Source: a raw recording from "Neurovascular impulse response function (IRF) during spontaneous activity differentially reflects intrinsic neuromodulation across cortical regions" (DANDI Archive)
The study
The authors image the dorsal cortex of awake, head-fixed mice by wide-field microscopy during spontaneous activity, and ask whether the coupling between neuronal activity and blood vessels depends on neuromodulation and arousal, and whether it differs across cortical regions.

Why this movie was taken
It is an excerpt of one of many resting-state recordings, not chosen for its content, and may be uneventful. Male Thy1-jRGECO1a mouse, about 131 days old, no stimulus. One of two imaged hemispheres, front up, midline at left (may be rotated or mirrored). Panels, left to right, same field, brighter meaning more: neuronal calcium (jRGECO1a dF/F, -3.4 to +3.7%); norepinephrine (GRAB-NE dF/F, -2.8 to +4.4%); total hemoglobin change (blood volume, -2.7 to +1.8 uM); deoxyhemoglobin change (-3.1 to +2.9 uM). Imaged at 10 Hz, 2 frames averaged: 141 frames, about 0.2 s apart, 0 to 28 s. Values are changes from baseline, spatially smoothed; black is outside the brain mask. Single cells are not resolved. Vessel outlines or dimming in panels 1-2 can be artefacts. No motion or bleaching correction was added. No pupil or whisking trace is supplied; scale not recorded.

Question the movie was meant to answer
How do calcium, norepinephrine, total hemoglobin and deoxyhemoglobin vary over time and across the cortex during spontaneous activity, and how, if at all, are they related?

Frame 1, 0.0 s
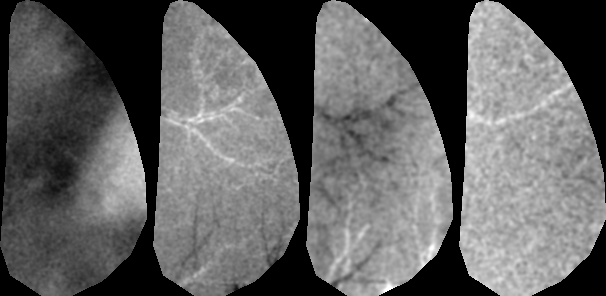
The dorsal cortex of one hemisphere is working as a neurovascular unit: neurons and neuropil signal with calcium, locus coeruleus axons release norepinephrine, and pial and penetrating vessels adjust the blood supply. In other work, a calcium rise is followed about a second later by arteriolar dilation, which raises total hemoglobin and washes out deoxyhemoglobin. Norepinephrine follows arousal and can constrict vessels, so the recording asks how far blood tracks local activity and how far it tracks brain state.

Activity is already patchy. Neurons in posterolateral cortex, probably lateral sensory areas, are well above baseline in jRGECO1a, while an adjoining oblique band running from the anterolateral edge toward central cortex is suppressed. GRAB-NE is comparatively even, so norepinephrine does not share that pattern; its bright branches follow vessels holding less blood and probably reflect reduced hemoglobin absorption rather than release.

A branching vessel tree in anterior-to-middle cortex sits below baseline blood volume, whereas several posterior vessels hold more. Its trunk, crossing from the midline to the lateral edge, is the one vessel that stands out for raised deoxyhemoglobin, so much of the tree is probably a vein carrying less oxygenated blood toward the midline rather than a constricted artery. Elsewhere deoxyhemoglobin is fairly uniform. The active patch has no matching deoxyhemoglobin drop, but one frame cannot reveal a delayed response.

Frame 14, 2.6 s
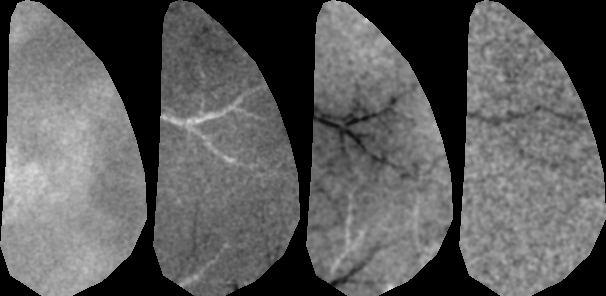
The cortex switches from a local lateral activation to a nearly hemisphere-wide one. Neurons in the lateral patch peak at 0.2 s and stay active to about 1 s, the strongest calcium shifting forward along the lateral edge, then quiet. At 2.6 s, within 0.2 s, calcium rises above baseline in about four fifths of the hemisphere, most strongly in posteromedial cortex, which had just been low. So rapid a spread suggests a shared thalamocortical or long-range cortical drive.

Total hemoglobin ripples across the whole hemisphere, fullest near 0.8 and 2.0 s. Lateral cortex rides this ripple but stays fuller than the rest from about 0.6 to 1.8 s, probably a delayed functional hyperemia following the lateral activity. No matching local deoxyhemoglobin drop is clear. GRAB-NE flickers around or slightly below its starting level with no sustained rise, so norepinephrine does not visibly precede the broad calcium event; it is too recent to judge its vascular response.

The crossing vessel's deoxyhemoglobin sinks gradually, from above tissue to level with it by about 1.2 s and below it by 2.6 s. That graded course suits a vein slowly receiving better-oxygenated blood.

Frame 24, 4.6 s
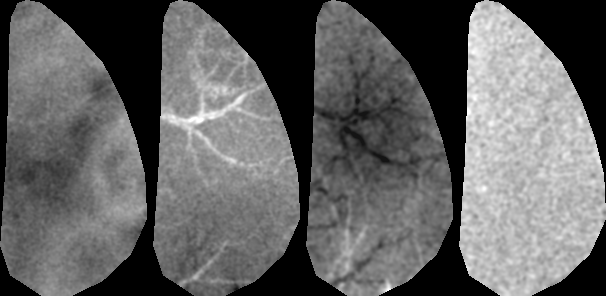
The cortex passes through a brief wave of blood delivery, then reverses. Neurons carry the broad calcium rise to its peak at 2.8 s and lose it by 3.0 to 3.2 s; activity becomes local again, a posterolateral focus at 3.6 s shifting to the lateral edge by 4.0 s and fading while the oblique central band is suppressed again. This recurring pattern suggests lateral sensory areas and their neighbours are driven in opposition.

Total hemoglobin rises almost everywhere, peaking at 3.2 s, and deoxyhemoglobin falls, lowest near 3.6 s. That order fits functional hyperemia after the broad calcium event, although the volume rise begins unusually early, so shared arousal or a pre-existing vascular oscillation could contribute.

Blood volume is already falling from 3.4 s, whereas GRAB-NE stays near baseline until it jumps at 4.2 s, mainly in anterior-to-middle cortex, where blood volume falls most. Norepinephrine therefore did not visibly start this loss; it may have deepened it, or less hemoglobin absorption could itself have brightened GRAB-NE, especially along vessels. Deoxyhemoglobin climbs steadily, by roughly 0.4 to 0.8 uM in each 0.2 s from 4.0 to 4.6 s, trailing the volume loss as expected when inflow falls while oxygen use continues.

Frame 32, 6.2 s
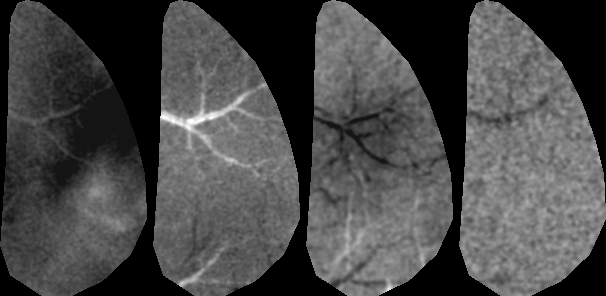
The cortex is resupplied with blood and then starts to lose it again, while its activity stays local. Total hemoglobin is lowest from 4.4 to 4.8 s, recovers by 5.2 to 5.8 s, least around the anterior-to-middle vessel tree, and falls again by 6.2 s. Deoxyhemoglobin peaks at 4.8 s, is still high at 5.2 s, then falls through 6.2 s, trailing the refill as expected if fresh arterial blood flushes it out. The crossing vessel follows, from high to below baseline, consistent with a draining vein.

No hemisphere-wide calcium rise precedes the refill, so arousal or an intrinsic vascular oscillation may drive it; in other work, vasomotion is only slightly reduced when cortical activity is silenced [PMC8282088]. GRAB-NE dips at 5.4 to 5.6 s, after refilling has begun, then partly recovers: relief from noradrenergic constriction could support the refill but does not visibly start it, and hemoglobin absorption could mimic it.

Anterolateral neurons flare at 5.6 to 5.8 s, fade, and by 6.2 s are strongly suppressed while posterolateral neurons activate, again suggesting opposed drive. Vessel outlines in calcium hint that hemoglobin or movement exaggerates this sudden drop.

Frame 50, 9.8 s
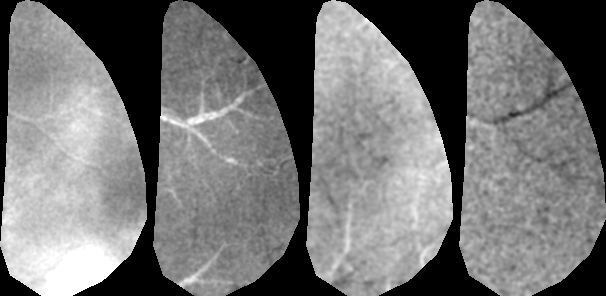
The cortex repeats the cycle of lost and restored blood volume, then enters its strongest calcium event so far. Total hemoglobin stays low around the anterior-to-middle vessel tree through 6.6 to 7.6 s as GRAB-NE brightens there, then recovers unevenly, with a dip at 8.6 s, and is high almost everywhere by 9.8 s. Deoxyhemoglobin stays raised through 8.6 s before falling, and the crossing vessel drops below baseline, probably as better-oxygenated blood washes through.

This second inverse swing fits noradrenergic constriction and its release. A granular ring in anterolateral cortex, bright at 7.4 s and dark at 9.2 s in GRAB-NE, is not a vessel in the hemoglobin signals; it may be the rim of a patch of stronger sensor expression, and its exaggerated swing would then report the sensor as well as absorption. The main branches fade almost to tissue level by 9.6 s as blood returns, as absorption predicts, but flare again at 9.8 s.

Neurons activate in shifting lateral patches until 9.2 s; by 9.8 s calcium is above baseline nearly everywhere, peaking posteriorly, probably in visual cortex. Blood was already refilling, so this event cannot have started the recovery. GRAB-NE also rises, by nearly 2% from 9.4 to 9.8 s, while blood volume is high, so its inverse relation to volume is not obligatory.

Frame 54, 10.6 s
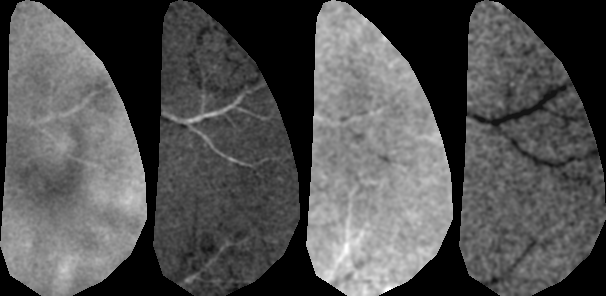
The cortex ends its widespread activation while its blood becomes fuller and better oxygenated. Neurons lose the posterior calcium peak within about 0.4 s; posterolateral cortex recovers from low calcium to a modest high by 10.6 s as a suppressed medial patch spreads into a crescent around a small central focus, so synchrony gives way to local, opposed activity.

Total hemoglobin stays high while tissue deoxyhemoglobin falls. The crossing vessel, its posterior branch and a posterior vessel drop most, as expected for veins carrying less-desaturated blood. Because refilling preceded the calcium peak and venous washout usually lags arteriolar dilation, this event can at most have added to it.

GRAB-NE falls across the hemisphere, consistent with noradrenergic release of constriction, although added blood could dim it too. The granular anterolateral ring darkens more than its surroundings although its blood volume changes no more than theirs, which favours a real fall in the sensor signal there over absorption alone. The bright GRAB-NE branches match the low-deoxyhemoglobin veins, so reduced deoxyhemoglobin absorption or its correction helps explain them, alongside low blood volume.

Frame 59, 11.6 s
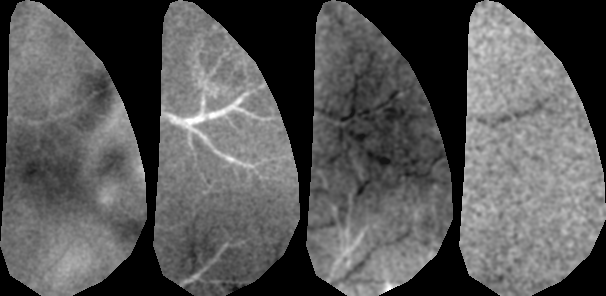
The cortex swings from full to depleted blood volume for a third time, most strongly in its anterior-to-middle part. Total hemoglobin is still high at 10.8 s, slips at 11.0 s and falls steeply to 11.6 s. The branching vessels stand out as emptiest, but they largely follow the crossing vein and its branches, so low venous filling behind constricted upstream arteries is likelier than constriction of these vessels themselves; posterior vessels keep more blood.

GRAB-NE brightens as volume falls, and the two reach their midpoints together, near 11.1 s. Its first step up at 11.0 s is partly reversed at 11.2 s, so it is no firm sign of a lead. Noradrenergic constriction fits, as does lost absorption; the granular anterolateral ring brightens more than its surroundings at equal blood loss, which absorption alone would not predict.

Neurons in the oblique central band are suppressed, deepest at 11.2 to 11.4 s, while posterolateral foci stay active. Reduced local demand may add to the central loss, but cannot explain the anterior loss.

Deoxyhemoglobin climbs smoothly and ever faster from 10.8 to 11.6 s, reaching its midpoint about 0.4 s after blood volume, even posteriorly. That lag fits slower washout while oxygen use continues.

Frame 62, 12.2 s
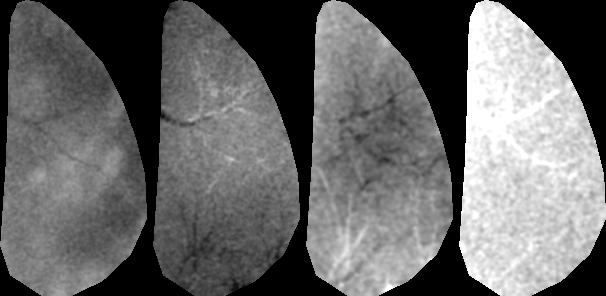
The cortex reaches the bottom of its blood-volume dip and starts to refill, yet its blood looks more deoxygenated. Total hemoglobin stays lowest along the anterior-to-middle vessels from 11.6 to 12.0 s, then rises by 12.2 s, most clearly anteriorly, while deoxyhemoglobin continues a steady climb to about 2 uM above baseline across the hemisphere, highest around the vein's trunk. The crossing vein and its branch turn from below to above their surroundings. Deoxyhemoglobin peaking after the volume minimum fits delayed drainage of blood that was desaturated during low flow; venous pooling could also raise both hemoglobin measures.

GRAB-NE falls as blood volume recovers, a third inverse swing compatible with noradrenergic release, but its main branch flips from brightest to partly dark within 0.2 s, too fast to trust as transmitter. Because that branch was brightest at 12.0 s, when its deoxyhemoglobin was already raised, my low-deoxyhemoglobin explanation was incomplete; its lost total hemoglobin fits better.

Central neurons recover from suppression by 12.0 s as lateral activity fades; this modest rise is too recent to explain the refill.

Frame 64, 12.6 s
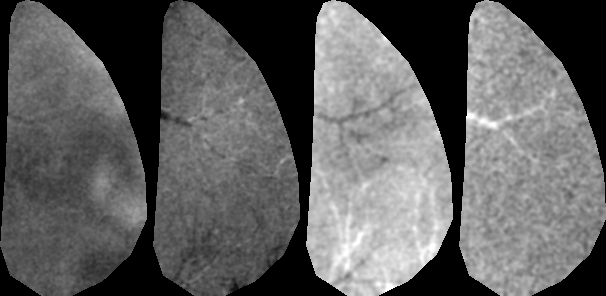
The cortex refills with better-oxygenated blood, ending its third depletion. Total hemoglobin climbs steadily from 12.2 to 12.6 s, anteriorly as well as posterolaterally, while tissue deoxyhemoglobin falls, steeply after 12.4 s. That opposite movement fits arterial inflow washing out deoxygenated blood and argues against continuing venous pooling, although a hemisphere-wide drop this fast may still be partly optical or movement. The crossing vein remains high as tissue clears, and its posterior branch fades, as expected if drainage lags.

That vein is also the clearest remaining line of low total hemoglobin, so low venous filling or spectral error, rather than arterial constriction, probably explains it.

GRAB-NE slips further in anterior-to-middle cortex, consistent with noradrenergic release or greater hemoglobin absorption.

Central neurons lose their modest activation and become suppressed as posterolateral foci switch on, the opposed pattern again. Anterior cortex refilled without a strong preceding calcium rise, so local demand explains it poorly.

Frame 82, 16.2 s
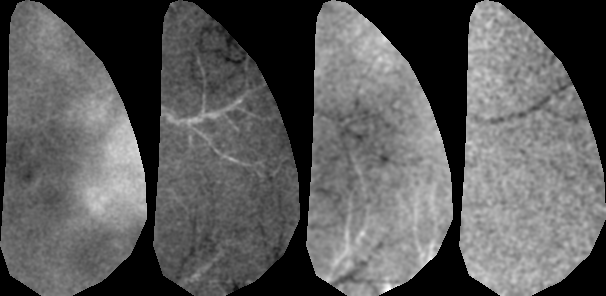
The cortex runs through a fourth cycle of lost and restored blood volume, about as deep as the third, and norepinephrine follows rather than leads it. Total hemoglobin falls from 12.8 s and is halfway down by about 13.2 s, whereas GRAB-NE steps up only at 13.6 s. It then stays raised until about 15.2 s, apart from a single dip at 14.4 s, while blood volume reaches its minimum at 14.4 to 14.8 s, deepest around the anterior-to-middle vessels. Norepinephrine may have sustained the depletion, but its timing does not show that it began it, and lost absorption could add to the rise. The granular anterolateral ring again swings more than its surroundings and darkens as blood returns.

Deoxyhemoglobin climbs from a low at 13.0 s to a high at 15.0 s, as expected if inflow falls while oxygen use continues; it then drops with refilling. The crossing vein stays high until 15.6 s and is low by 16.2 s, fitting delayed washout.

Neurons in the oblique band are suppressed during the volume loss, so lower demand may contribute. The strong lateral activation at 16.2 s follows the start of refilling and cannot have triggered it.

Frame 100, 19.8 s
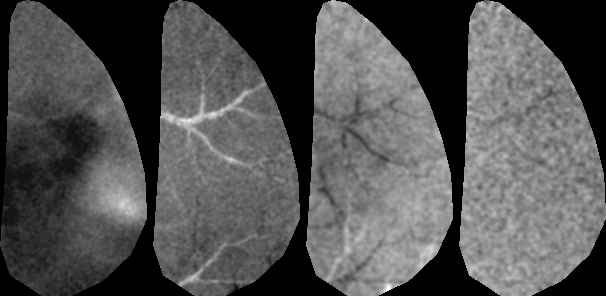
The cortex pauses its large blood-volume swings and shows a clearer sign of local supply following local activity. Lateral neurons stay active from 16.2 to about 17.6 s, with further activity anteriorly, strongest near 17.0 s. Lateral total hemoglobin peaks at 17.2 s, about a second after the lateral calcium peak, and rises further above baseline than elsewhere, while lateral deoxyhemoglobin dips lower than the rest at 17.4 s. That delay and local washout fit functional hyperemia added to a hemisphere-wide ripple in blood volume.

GRAB-NE rises briefly at 16.8 s, one sample after a dip in blood volume, so constriction and lost absorption cannot be separated. Afterwards it only flickers near or below baseline, without a sustained trend, as blood volume stays within a narrow range.

The crossing vein and its posterior branch keep low deoxyhemoglobin until 18.6 s, then fade toward their surroundings, probably as better-oxygenated drainage ends.

Neuronal activity reaches anterolateral cortex by 18.6 s, without a clear matching hyperemia. By 19.8 s, central and medial neurons are deeply suppressed beside a posterolateral focus, the opposed pattern again.

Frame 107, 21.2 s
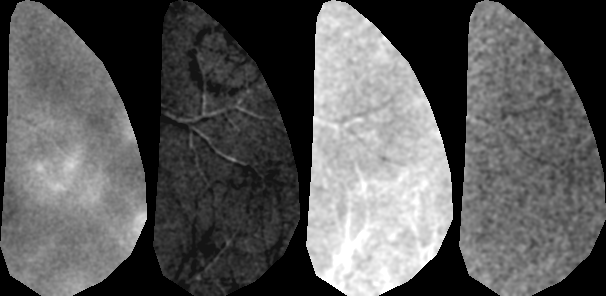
The cortex mounts its clearest sequence so far of widespread activity followed by blood delivery. The medial suppression lifts as lateral activity spreads, and by 20.4 s neurons are active across most of the hemisphere, strongest centrally and posteriorly. Total hemoglobin dips around the anterior-to-middle vessels until then, turns upward by 20.8 s and is high everywhere by 21.2 s, most strongly along branching posterior vessels, probably dilating arteries. Deoxyhemoglobin falls as volume rises, as expected of arterial inflow. Unlike earlier refills, this one follows the calcium rise, so functional hyperemia is plausible, although the rebound from the dip may contribute.

GRAB-NE stays near its earlier level at 20.8 s and falls sharply only afterwards, so a drop in norepinephrine probably did not start this refill. Its darkest lines include the filling posterior vessels, so hemoglobin absorption likely exaggerates any real decline.

Calcium meanwhile retreats to central foci. The crossing vein's flip from low to high volume within 0.6 s may be partly movement or spectral error.

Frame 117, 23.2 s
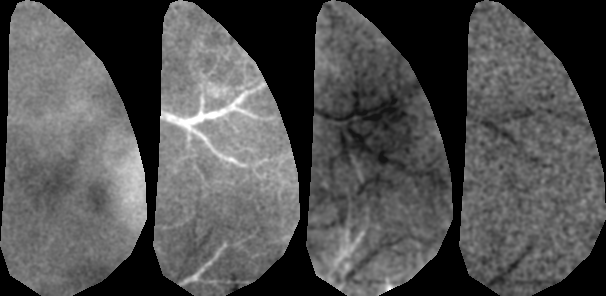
The cortex completes the blood response to its widespread activation, then drains again. Total hemoglobin is already slipping by 21.6 s, but deoxyhemoglobin reaches its low only at 21.8 s, especially in the crossing vein and a posterior vein. Calcium, then volume, then venous washout within about 1.5 s of the 20.4 s event strengthens the case for functional hyperemia, although the vein's abrupt drop may be partly optical.

Blood volume then falls steadily, steeply after 22.8 s and deepest around the anterior-to-middle vessels, while several posterior vessels keep more. GRAB-NE climbs throughout without a clear lead, so noradrenergic constriction, hyperemia ending and lost absorption cannot be separated. Its main branch is brightest at 23.2 s, when the vein holds least blood rather than least deoxyhemoglobin, again favouring lost total absorption.

Neurons switch from central to lateral activity by 22.2 s. Lateral cortex stays fuller than central cortex but still loses blood, so local demand does not override the wider swing.

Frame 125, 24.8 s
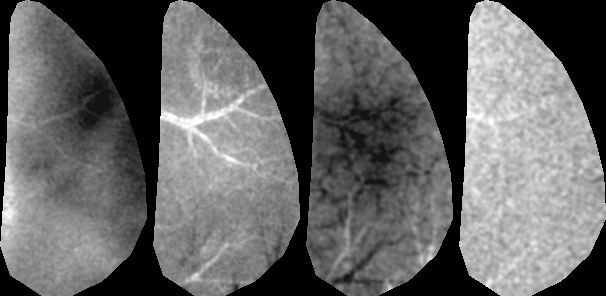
The cortex sits at the bottom of a fifth loss of blood volume, and norepinephrine makes its largest rise only after the blood has gone. Total hemoglobin has already reached its low at 23.2 s; GRAB-NE then jumps by about 1.6% within 0.2 s, most in anterior-to-middle cortex, holds until 23.8 s and recedes by 24.2 s. Blood volume hardly changes meanwhile, so lost absorption alone would not predict the jump, and the granular anterolateral ring brightens most. This is the best candidate so far for a genuine norepinephrine pulse. It cannot have started the loss, but may help hold vessels constricted as depletion persists and its deficit spreads into finer central vessels by 24.8 s. Falling oxygenation during the jump leaves some optical contamination possible.

Deoxyhemoglobin rises gradually everywhere, as expected when inflow stays low while oxygen use continues. The crossing vein is above tissue from 23.6 to 24.2 s, then largely blends in as tissue catches up.

Neurons in the oblique band become suppressed, most deeply at 24.6 s, beside lateral activity that peaks at 24.2 s; by 24.8 s lateral cortex quiets and medial and posterior cortex activates. The deepest suppression follows the onset of volume loss, so reduced demand cannot have started it. Vessel outlines in calcium suggest hemoglobin or movement exaggerates this last switch.

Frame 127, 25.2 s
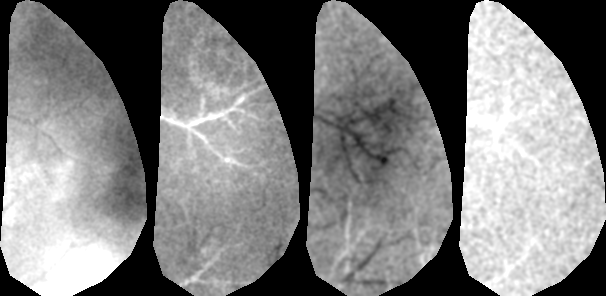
The cortex launches another broad activation while still short of blood, a useful test of whether supply follows. Medial and posteromedial neurons, probably retrosplenial and parietal, rise sharply by 25.0 s; by 25.2 s calcium is strongest toward the posterior edge, probably visual cortex, though medial cortex is still active, and lateral cortex stays comparatively quiet. A shared long-range drive reaching most of the hemisphere within 0.2 s fits this, with activity lasting longest posteriorly.

Total hemoglobin plunges across a wide area around the anterior-to-middle vessels at 25.0 s, then rebounds broadly by 25.2 s. Vessels cannot empty and refill that fast, and the strongest swing lies anterior to the calcium peak, so neither functional hyperemia nor constriction explains it well. Deoxyhemoglobin dips at the deepest apparent volume loss, then jumps everywhere, and the crossing vein flips from below to above tissue. Oxygen use cannot reverse this fast either, so movement or spectral error likely contributes to both hemoglobin signals here. Calcium stays high at 25.2 s after blood volume has rebounded, so the activation itself is not that artefact.

GRAB-NE's branches brighten and dim with this volume swing, favouring absorption, while tissue norepinephrine changes little.

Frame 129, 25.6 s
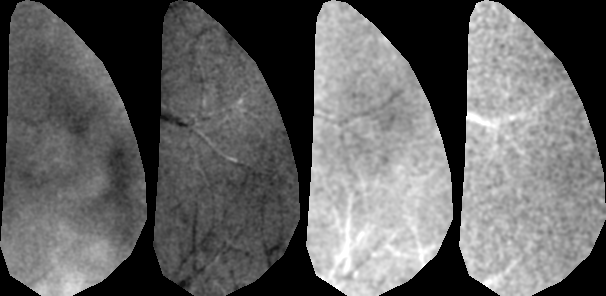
The cortex follows its broad activation with a refill, repeating the 21 s sequence. Neurons lose medial calcium by 25.4 s and keep only a modest posterior remnant by 25.6 s, as total hemoglobin climbs everywhere, most strongly along branching posterior vessels, probably dilating arteries. The match between the strongest filling and the posterior calcium peak about 0.4 s earlier makes functional hyperemia plausible. Anterior cortex also refills without comparable activity, however, so relaxation of its constricted supply or a rebound probably contributes.

Deoxyhemoglobin falls across tissue as volume rises, fitting arterial inflow, while the crossing vein's midline stem and a posterior vein stay high, consistent with delayed drainage.

GRAB-NE falls broadly alongside the refill, without a lead. Noradrenergic release may be ending, but the filling posterior vessels appear as dark lines in it, so absorption exaggerates the drop. The vein's stem turns dark where deoxyhemoglobin remains high, so total hemoglobin alone does not explain that artefact.

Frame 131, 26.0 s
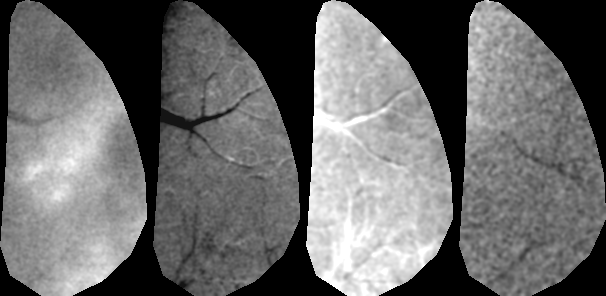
The cortex completes the refill and oxygen washout after its posterior activation, while a new activation spreads from the centre. Total hemoglobin keeps rising through 26.0 s, now anteriorly too, and deoxyhemoglobin falls across tissue, following calcium by under a second. The crossing vein loses its high deoxyhemoglobin as its volume turns from low to high, and its posterior branch drops below tissue, as expected if better-oxygenated blood reaches the drainage. Most of that volume flip takes 0.2 s, so movement or spectral error probably adds to it.

Neurons flare in lateral foci at 25.8 s; by 26.0 s calcium is above baseline over nearly three quarters of the hemisphere, strongest along the oblique central band, with three medial foci, while adjoining lateral cortex is quieter. The usually suppressed band can therefore take the active side of the opposed pattern. This began after filling was under way and did not cause it.

Tissue GRAB-NE is low at 25.8 s and recovers partly despite the added blood. Its vein turns very dark, and paired bright and dark edges along the branches suggest displacement as well as absorption, not transmitter loss.

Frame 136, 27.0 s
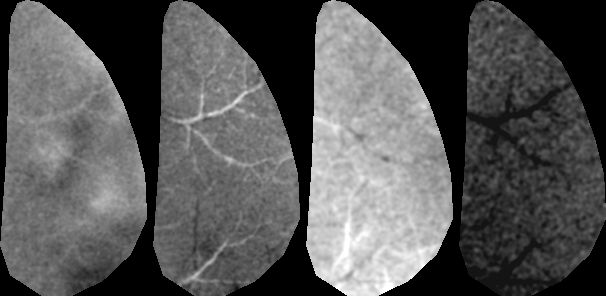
The cortex reaches another widespread activation and moves into a strong venous washout as that activity collapses. At 26.2 s calcium is above baseline almost everywhere, as broadly as in the earlier hemisphere-wide events, though strongest in the oblique band and medially. It then shrinks to one focus, probably in medial parietal or retrosplenial cortex, which is gone by 26.8 s; a posterolateral focus takes over as the band beside it becomes suppressed, restoring the opposed pattern.

Total hemoglobin slips at 26.2 s, recovers by 26.6 s and stays high, especially along posterior vessels, without a local rise matching the medial focus. Deoxyhemoglobin falls progressively to 27.0 s, deepest in the crossing and posterior veins, fitting sustained arterial inflow after the 25 s activation and probably prolonged by this one. The vein's volume flip at 26.0 s reverses within 0.2 s, so I should have read it mainly as movement or spectral error.

GRAB-NE is lowest at 26.4 to 26.8 s, with the granular anterolateral ring darkest, then rises by 27.0 s while blood stays full. Noradrenergic tone may be returning before any constriction, but GRAB-NE's brightest branches now match low-deoxyhemoglobin veins, so deoxyhemoglobin absorption or its correction contributes again.

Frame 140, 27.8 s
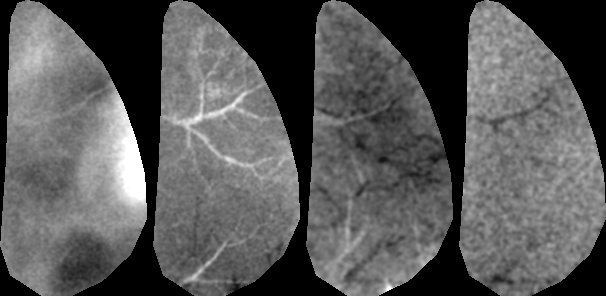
The cortex ends its washout and begins another loss of blood volume, while its lateral neurons fire in one of the strongest local activations seen. Total hemoglobin falls from 27.2 s, so fading hyperemia may begin the decline. GRAB-NE dips at 27.2 s but is climbing overall and brightens broadly at 27.6 s, when blood volume is already partway down; the rise and the loss overlap, and this time norepinephrine does not trail. Noradrenergic constriction may therefore contribute, with absorption adding to the vessel texture. Volume falls furthest in anterior-to-middle cortex and along fine lateral vessels, some of them branches of the crossing vein, so which vessels constrict cannot be told.

Deoxyhemoglobin climbs throughout as inflow falls, and the crossing vein fades toward tissue. That vein stays bright in GRAB-NE though no emptier than tissue, so lost total hemoglobin cannot explain it here.

Neurons of the oblique band are deeply suppressed at 27.6 s, then recover as lateral cortex, probably sensory, surges at 27.8 s. Lateral vessels empty despite this surge, but any hyperemia would come later.

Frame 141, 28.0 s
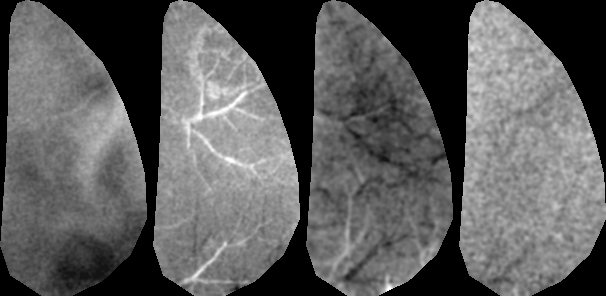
The cortex ends the movie at the low of its sixth loss of blood volume, as the lateral activation collapses. Lateral neurons drop from near the display ceiling to below their surroundings within 0.2 s, faster than jRGECO1a usually decays (half-decay about 0.4 s in mouse visual cortex [PMC4846379]), so movement or imperfect hemoglobin correction may exaggerate the fall. A narrow strip along the oblique band stays active beside them, briefly reversing the usual opposition.

Total hemoglobin no longer falls: it holds at its low, deepest around the anterior-to-middle vessels, while posterior vessels stay fuller. GRAB-NE brightens further across tissue, most in anterior-to-middle cortex, without further blood loss, so lost absorption does not fully explain this rise. Together with the 27.6 s rise, it fits norepinephrine helping to hold vessels constricted. The granular anterolateral ring brightens most, as expected if a sensor signal contributes.

Deoxyhemoglobin rises everywhere and the crossing vein blends into tissue, consistent with slower washout. Its posterolateral branch is now depleted of volume yet bright in GRAB-NE, so lost absorption can contribute there. Lateral cortex has gained little blood, but the recording stops too soon to test for delayed hyperemia.

